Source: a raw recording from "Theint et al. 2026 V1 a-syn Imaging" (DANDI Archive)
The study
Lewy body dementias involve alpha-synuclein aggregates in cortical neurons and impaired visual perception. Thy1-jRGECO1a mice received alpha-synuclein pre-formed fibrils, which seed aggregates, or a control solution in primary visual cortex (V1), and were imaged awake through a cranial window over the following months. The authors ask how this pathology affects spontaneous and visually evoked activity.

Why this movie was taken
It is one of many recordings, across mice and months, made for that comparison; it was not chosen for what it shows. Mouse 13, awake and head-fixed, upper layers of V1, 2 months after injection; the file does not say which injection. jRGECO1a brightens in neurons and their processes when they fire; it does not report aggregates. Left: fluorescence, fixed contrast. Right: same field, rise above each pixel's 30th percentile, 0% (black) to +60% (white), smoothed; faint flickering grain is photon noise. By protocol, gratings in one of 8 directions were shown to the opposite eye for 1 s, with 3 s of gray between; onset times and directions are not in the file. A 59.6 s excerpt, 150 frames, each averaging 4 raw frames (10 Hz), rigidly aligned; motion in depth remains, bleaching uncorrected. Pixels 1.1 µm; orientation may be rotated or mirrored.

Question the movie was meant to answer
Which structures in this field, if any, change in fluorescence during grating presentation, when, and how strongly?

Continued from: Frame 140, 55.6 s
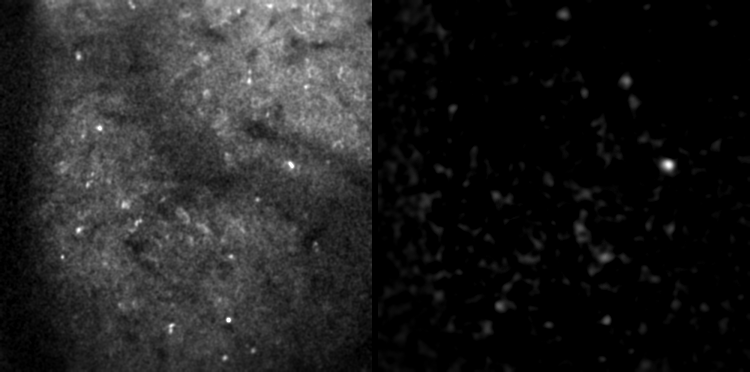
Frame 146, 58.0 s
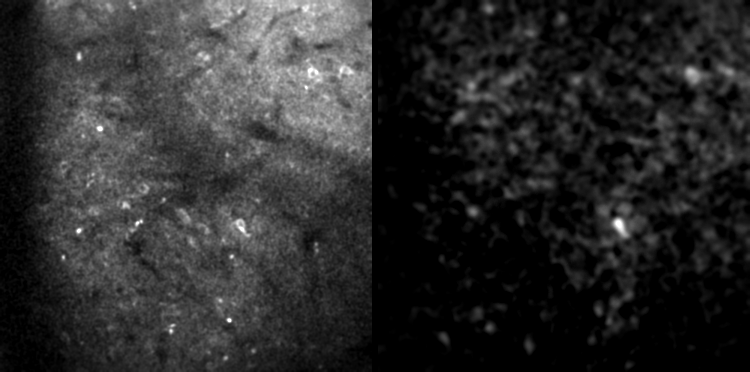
One neuron right of centre becomes the strongest calcium candidate at 58.0 s, as the tissue comes back from its displaced depth and the neuropil rises across the upper field. A faint profile is already visible at its site from 56.4 s with little signal; by 58.0 s it is a bright ring-shaped soma with a short process, and part of it saturates. A spike burst could load both with calcium. The same neuron saturated twice, at 33.2 and 34.0 s, in other depths, so it does fire, but the return of the focal plane between 57.2 and 58.4 s probably helps it to appear so suddenly. The same applies to the neuropil and to two upper-right rings, which brighten in the same step while the lower field stays low.

Earlier, still at the displaced depth, the compact body below the large vessel shadow dims at 56.0 s, recovers at 56.4 s and is nearly lost by 57.2 s, an uneven course that could be repeated bursts or small depth changes. The lower body of the pair above the short bent structure brightens at 56.0 s, weakens at 56.4 s and is gone by 56.8 s, consistent with another brief burst. No grating can be assigned.

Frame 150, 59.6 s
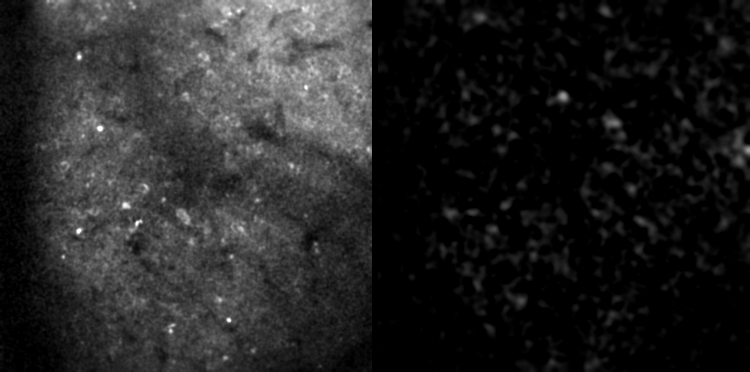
The neuron right of centre sheds its calcium signal over about 0.8 s: the top of the scale at 58.0 s, moderate in place at 58.4 s, near baseline by 58.8 s. Its faint ring stays visible after the bright process has gone. That stepwise decline, with the soma still in focus and the depth almost settled, fits calcium clearance after a burst and strengthens the firing reading of 58.0 s.

Activity then passes to other cells. A compact upper-field body is weakly raised at 58.4 s, saturates at 58.8 s and is gone by 59.2 s, so brief firing or passage through focus could explain it. A small ring-shaped profile in the upper central field rises at 59.2 s and holds at 59.6 s, as a modest somatic transient would.

The neuropil ebbs gradually. The two upper-right rings fade with it in even steps rather than vanishing, and the outlines stay nearly the same from 58.4 s, so clearance of calcium now explains the dimming better than movement. The excerpt ends with sparse candidate firing and no response attributable to a grating.

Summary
Thy1 pyramidal neurons in V1 admit calcium when they spike; jRGECO1a binds it and brightens, then dims as pumps and exchangers clear it. Here, small sets of neurons or processes brightened one after another, never as a sustained ensemble. The best firing candidates rose and decayed in place: a right-edge ring-shaped soma (5.2–6.4 s), two upper-right somata (18.4–18.8 s, one again at 42.0–42.8 s and both around 47.2–47.6 s), an oval soma right of centre (22.4–22.8 s), another right-edge ring (27.6–28.4 s), a lower-right ring (34.4–35.6 s) and a neuron right of centre (33.2, 34.0 and 58.0–58.4 s). The clearest joint rise was at 8.8 s. The lower end of the short bent structure and the compact body above it fired repeatedly and independently.

Neuropil rose broadly at 0.8–2.8, 16.0–16.4, 21.2–22.4, 41.6–42.0 and 47.6 s, as shared input could cause. Tissue clearly changed depth twice, at about 33–37 and 52–57.6 s, to the same alternative plane; bodies seen only then were probably entering focus. The neuropil falls at 11.2, 13.2, 43.2, 46.0 and 48.0 s left cell and vessel outlines unchanged, so calcium clearance or a lull in input fits them better than movement, though a very brief jerk at 11.2 s cannot be excluded.

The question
This movie answers partly which structures change, and not at all whether gratings drive them. Individual somata, compact bodies and neuropil all changed. The strongest local rises reached at least +60%, where the scale clips; neuropil rises averaged at most about 12% over the field. Onsets and directions are missing. Neither the neuropil nor the timing of local events recurred at the 4 s stimulus cycle, and no single site did convincingly. That matters because a recording of the same mouse a month later shows both recurring clearly at 4 s by the same measure. Weak or sparse visual responses could still be hidden here, in a single minute with differing directions. Spontaneous firing, arousal and, in the two displaced episodes, movement remain alternatives. With the injection unknown, nothing here bears on alpha-synuclein's effect.

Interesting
1. The compact body above the short bent structure brightens in about 14 episodes, saturating at 0.0, 5.2, 17.2–17.6, 37.2–38.0 and 45.6 s, often for a second or more, in surroundings that look the same at high and low signal. Its half-maximum width is about 7 µm, roughly half that of a ring-shaped soma. A bursting small cell, the cap of a soma or a thick process could all do this; I favour real calcium over focus. Fast volumetric imaging with a calcium-independent marker would show what it is.

2. Several bright puncta persist without rises. Over the minute the neuropil dims by about 10% while a set of steady puncta keeps its brightness, so the decline is probably not simple bleaching. They may be unresponsive jRGECO1a in lysosomes, as described in mouse V1 (PMC4846379) and in Thy1-jRGECO1a lines (PMC6181368), or lipofuscin. Their stability is clear, their identity a guess. Spectral imaging and post-mortem LAMP1 staining, with phospho-synuclein staining to check any link to pathology, could test this.

3. The network was quietest at 48.4–48.8 and from 50.8 s, just before the second displacement. A change of behavioural state might first quiet the cortex and then move it, or the order may be chance: the first displacement also began in quiet tissue, but two cases prove little. Recording running and pupil size alongside depth-corrected imaging would test it.

